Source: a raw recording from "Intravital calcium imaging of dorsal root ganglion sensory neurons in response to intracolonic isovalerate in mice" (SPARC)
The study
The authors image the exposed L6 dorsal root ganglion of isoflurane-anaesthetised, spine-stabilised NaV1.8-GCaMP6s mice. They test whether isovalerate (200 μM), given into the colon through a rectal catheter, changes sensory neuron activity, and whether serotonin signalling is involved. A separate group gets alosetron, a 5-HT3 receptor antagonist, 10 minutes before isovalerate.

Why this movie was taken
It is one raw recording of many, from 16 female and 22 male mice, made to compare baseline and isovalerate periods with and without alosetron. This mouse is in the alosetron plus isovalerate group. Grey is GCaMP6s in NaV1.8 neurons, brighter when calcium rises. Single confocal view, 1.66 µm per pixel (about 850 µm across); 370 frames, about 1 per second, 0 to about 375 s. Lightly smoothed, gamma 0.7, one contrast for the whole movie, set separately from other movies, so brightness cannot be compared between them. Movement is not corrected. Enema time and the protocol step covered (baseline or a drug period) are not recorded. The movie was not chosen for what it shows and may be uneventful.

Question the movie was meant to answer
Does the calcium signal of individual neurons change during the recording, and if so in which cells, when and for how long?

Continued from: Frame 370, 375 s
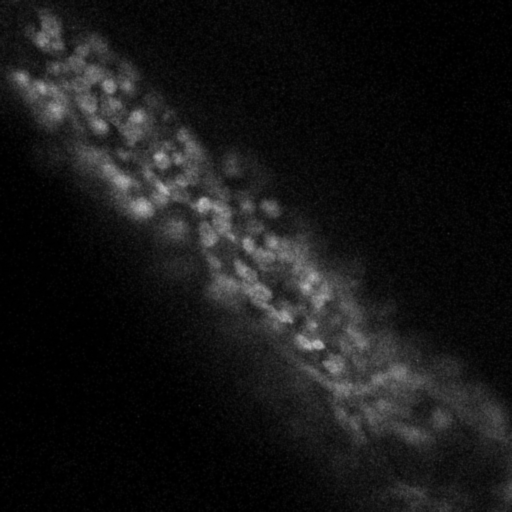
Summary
The L6 ganglion holds somata of sensory neurons whose spikes open voltage-gated calcium channels. GCaMP6s then brightens, and fades as pumps and buffers clear calcium. Throughout 0–375 s most NaV1.8 neurons stay near rest at any moment, but some 45 cells show clear transients, about two-thirds of them more than once. The outer-margin soma bursts about 20 times or more beside a steady partner. A mid-ganglion soma fires at 30, 85, 102, 185, 228, 266 and 336 s, and a small soma near the bright end at 83, 149, 277 and 367 s, each time about sixfold. Twice, firing becomes denser: about 17 cells start strong transients at 68–78 s, with activity raised until about 100 s, and more than a dozen start at 191–202 s, about nine of them in both. Onset rates reach about 20 per 10 s, against about five before each surge. Quiet tissue keeps its sharpness in the first surge and nearly so in the second, so focus is a poor explanation, although slow drift and small movements make some faint events uncertain.

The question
Yes, individual calcium signals change. Most transients last about 3–10 s, with half-decays of 2–5 s. The clearest brighten and fade in place beside steady neighbours: the outer-margin soma throughout, the mid-ganglion soma seven times, the small bright-end soma four times, and the soma near the elongated pair, nearly quiet until 233 s and then active at 233–265, 279–297 and 301–314 s. One small mid-ganglion soma is silent until 69 s and then bursts frequently to the end. The movie answers which cells change, when and for how long for strong events; weak and deep cells remain uncertain. It cannot link activity to isovalerate, alosetron or the colon.

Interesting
1. The two surges recruit overlapping, scattered neurons, several of which barely fire otherwise. A shared trigger is probable: colonic or other pelvic organ contraction, the enema, slight tissue movement, or vessel motion within the ganglion. In other work vessel movement preceded clustered firing after nerve injury, but not in uninjured ganglia (PMC12140901). That the surges are more than chance is fairly certain; their cause is unknown. Simultaneous colonic pressure recording, colonic retrograde tracing and local anaesthetic on the peripheral nerve would separate these.

2. Some neurons repeat events of nearly fixed size at long intervals: a deep profile at a strand's end six times, 54–76 s apart, and a narrow far-end cell four times, 74–83 s apart. This could be intrinsic pacing or a slow organ rhythm. Recurrence is fairly certain, regularity less so from so few events. Longer recordings with the peripheral nerve blocked would test whether the rhythm arises in the periphery.

3. The two brightest cells near one end fall smoothly to about a quarter to a third of their starting signal, while adjacent cells keep roughly 80–108% of theirs. General bleaching or loss of focus therefore explains little of it. Slowly falling calcium in initially loaded cells is probable, though faster bleaching of the brightest cells remains possible. Confidence is moderate. A calcium-insensitive co-label, or a pause in illumination, would test it.

